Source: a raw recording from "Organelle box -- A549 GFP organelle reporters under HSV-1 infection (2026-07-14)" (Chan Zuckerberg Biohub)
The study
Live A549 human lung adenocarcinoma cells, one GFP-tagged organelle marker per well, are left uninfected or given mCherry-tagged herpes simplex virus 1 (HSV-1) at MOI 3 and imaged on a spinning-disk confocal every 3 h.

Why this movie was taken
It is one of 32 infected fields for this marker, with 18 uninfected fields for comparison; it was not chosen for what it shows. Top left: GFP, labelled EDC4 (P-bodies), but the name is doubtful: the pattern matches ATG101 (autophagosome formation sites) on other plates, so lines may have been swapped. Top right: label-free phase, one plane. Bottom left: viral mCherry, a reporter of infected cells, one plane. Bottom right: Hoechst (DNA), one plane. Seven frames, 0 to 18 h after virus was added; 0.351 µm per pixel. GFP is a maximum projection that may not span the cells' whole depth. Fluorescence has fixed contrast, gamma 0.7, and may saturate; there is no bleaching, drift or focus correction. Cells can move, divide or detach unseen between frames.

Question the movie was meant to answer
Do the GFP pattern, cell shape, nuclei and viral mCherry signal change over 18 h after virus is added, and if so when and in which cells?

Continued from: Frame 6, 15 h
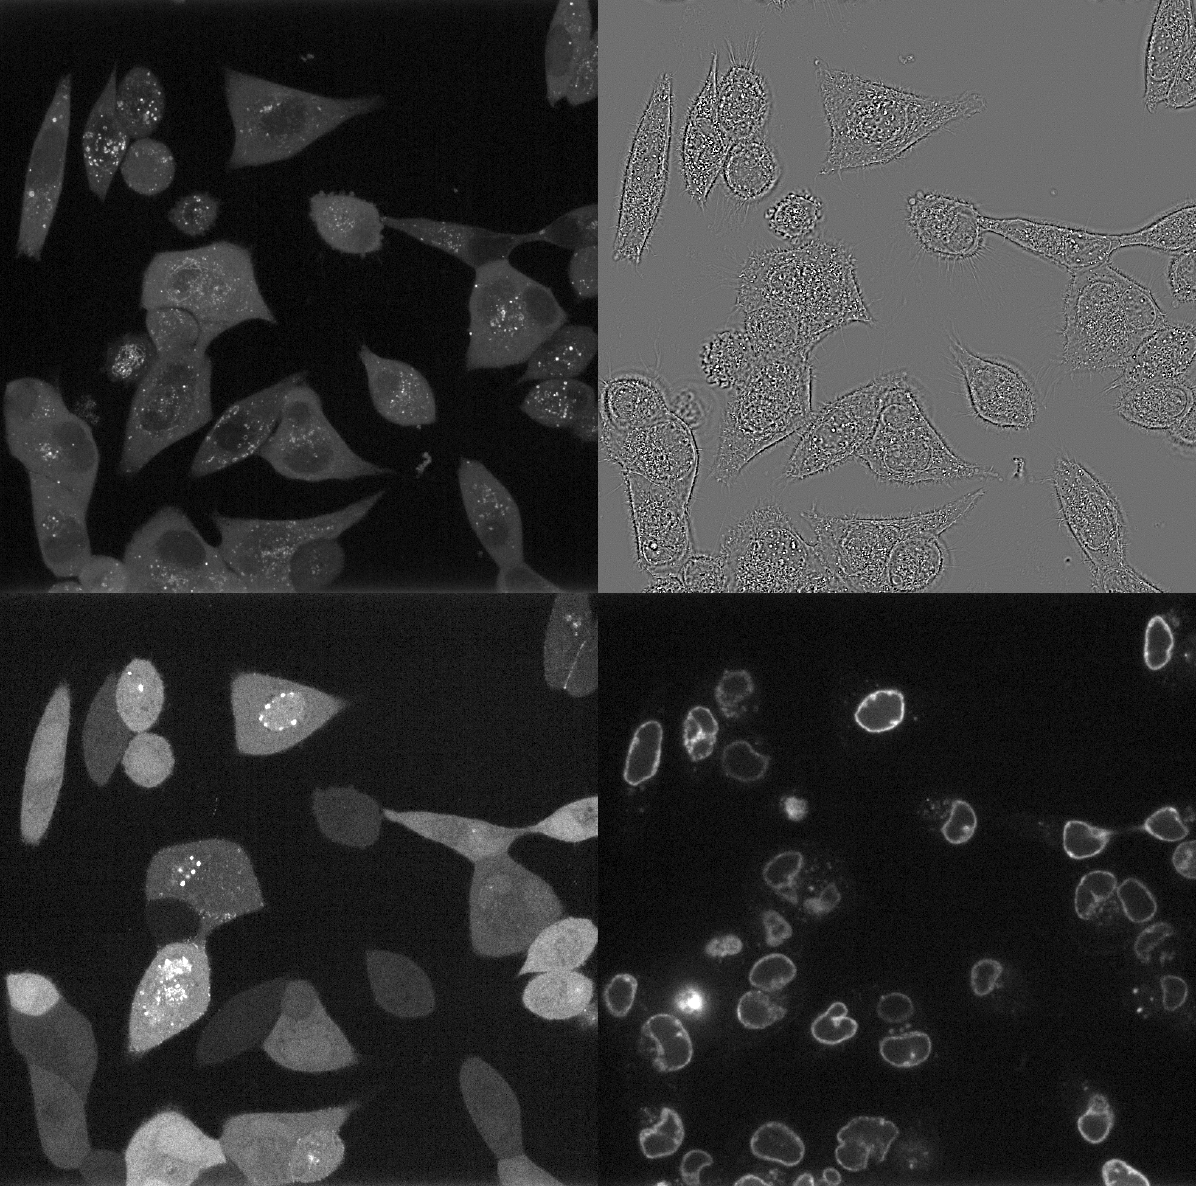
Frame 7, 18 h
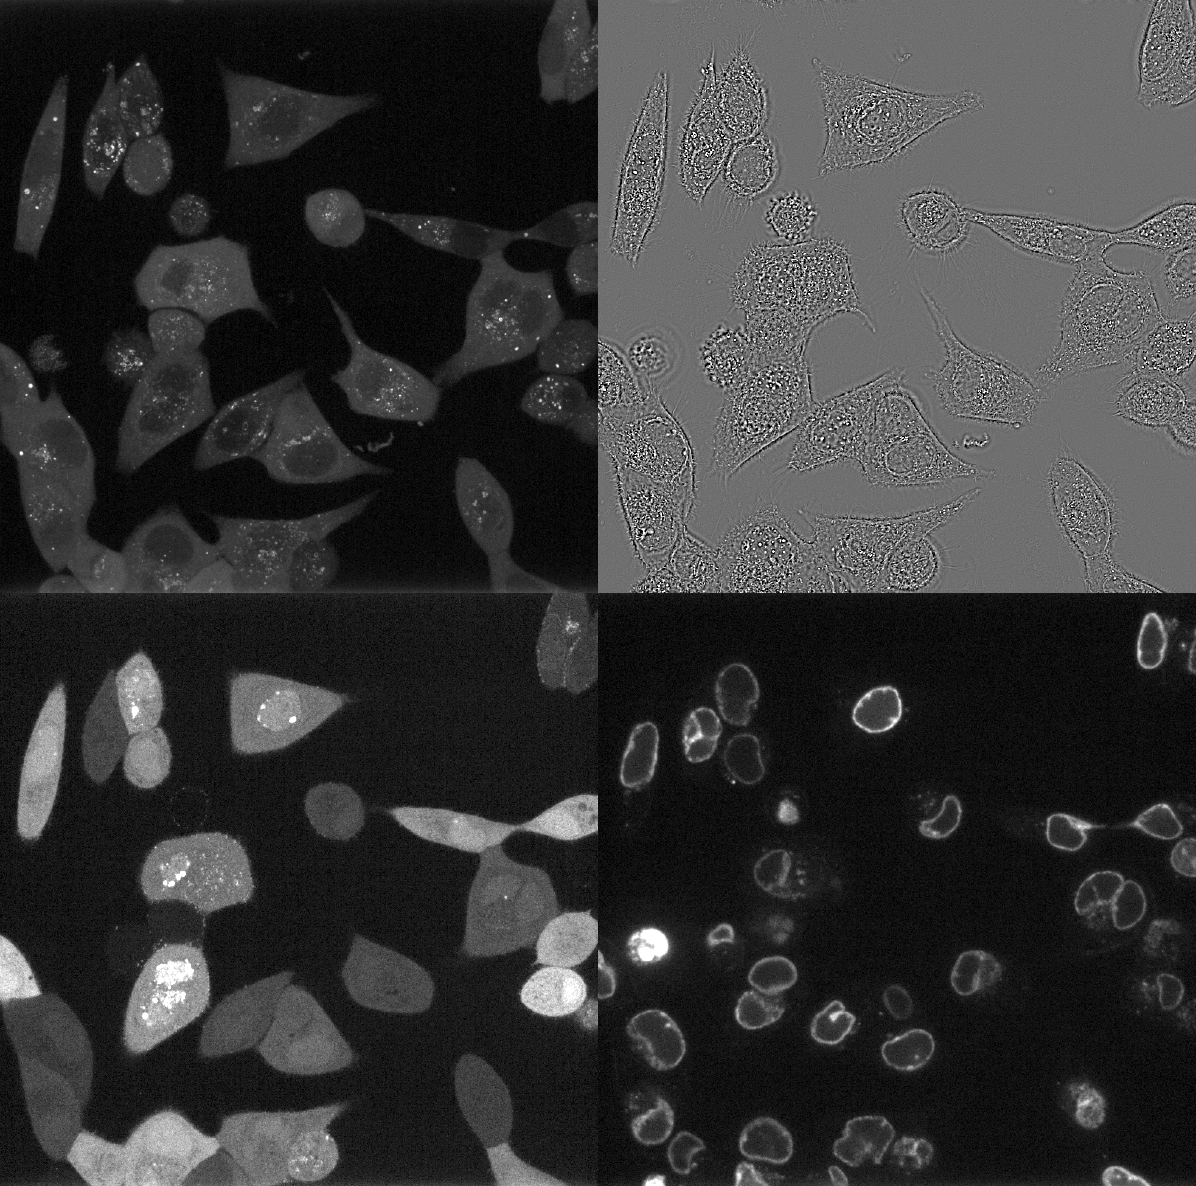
The virus is consolidating late protein accumulation or assembly in the advanced cells, and its products may now be reaching neighbours. In the upper island cell, mCherry foci have expanded into patches over the nucleus and granules have spread through the cytoplasm. The binucleate cell's granules have packed into dense masses, while the top cell keeps fewer, larger foci at its nuclear rim, perhaps by merging.

Fine mCherry specks, only a few at 15 h, now ring the blebbing cell with compact DNA, although its interior stays dark. These could be released virions or viral proteins stuck to its surface; they do not show entry. Other cells lag: a lower right-hand cell has just concentrated mCherry in its nucleus, and the ragged small cell on the island's left flank has only now become faintly positive.

Rounding remains reversible: the tapered upper-left cell has partly re-elongated around an enlarged, rimmed nucleus, and the formerly spherical central cell has spread further and sent out a process, but the cell that had trailed retraction fibres is now a smooth sphere. GFP puncta thin out around the upper island nucleus yet persist elsewhere, so no cell-wide loss of this marker is shared by all infected cells by 18 h.

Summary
HSV-1 expresses its genes in waves, replicates DNA in the nucleus and then assembles particles; here, A549 cells went through this at different speeds. Cells began to separate by 3 h without detectable mCherry, and by 9 h the area they covered had halved. By 6 h at least five cells expressed dim, mostly cell-wide mCherry. By 9 h some had foci over nuclei, and about half of nuclei had rimmed chromatin, sharpest in the top cell, probably because unlabelled replication compartments displaced it. By 12 h mCherry filled about 80% of cell area and about two-thirds of nuclei were rimmed. From 12 to 18 h foci merged or packed into masses in a few advanced cells and beads lined a cell border, consistent with late protein accumulation or assembly. Differences in viral dose, entry time or permissiveness probably explain the staggering. Cells rounded and respread, so rounding was not a terminal stage. GFP puncta rearranged cell by cell and persisted in many positive cells, but the field held about 40% fewer countable puncta by 18 h. One cell was abnormal at 0 h and blebbing by 6 h, with no mCherry in its interior throughout, so its death probably predates infection.

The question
Largely yes. mCherry clearly changes: absent at 0 and 3 h, dim in a few cells at 6 h, stronger with foci at 9 h, and in most cells by 12 to 18 h. Nuclei also clearly change, with chromatin margination starting in some positive cells at 6 h and widespread by 9 to 12 h; two uninfected fields show almost none. Cell shape changes before the reporter and later does not track it cell by cell, but infection is the likely cause of the field-wide contraction: three infected fields lost about 40 to 50% of their covered area, while two uninfected fields spread by 30 to 40% and gained nuclei. GFP changes unevenly between cells. Countable puncta fell by about 40 to 60% in the infected fields, but not in the uninfected ones; because the fall follows contraction, and puncta per covered area changed little here, stacking in thicker cells could explain part or all of it. The marker's uncertain identity prevents a P-body or autophagy conclusion.

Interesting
1. Reporter brightness and foci are uncoupled. The left spindle cell is bright but lacks clear foci at 15 and 18 h, whereas the dimmer upper island cell has them. Some cells may stall before assembly, foci may lie outside the plane, or foci may be aggregates of tagged protein without capsids. Moderately sure; test with z-stacks and staining for capsid and late proteins.

2. Two right-hand cells, separate at 6 h, seem to share one outline from 9 h, with two nuclei pressed together at 15 and 18 h. The binucleate island cell likewise appears between 3 and 6 h where separate nuclei had stood. This could be virus-induced fusion, or overlap. Low confidence; test with a membrane dye, faster imaging and mixed-colour cells.

3. mCherry specks collect on the blebbing cell, about three at 15 h and ten at 18 h, while its interior stays dark. Dying cells may trap virions or viral debris, perhaps removing infectious virus. Moderately sure of the specks, unsure of their nature; test with surface glycoprotein staining, electron microscopy and virus-binding assays on apoptotic cells.

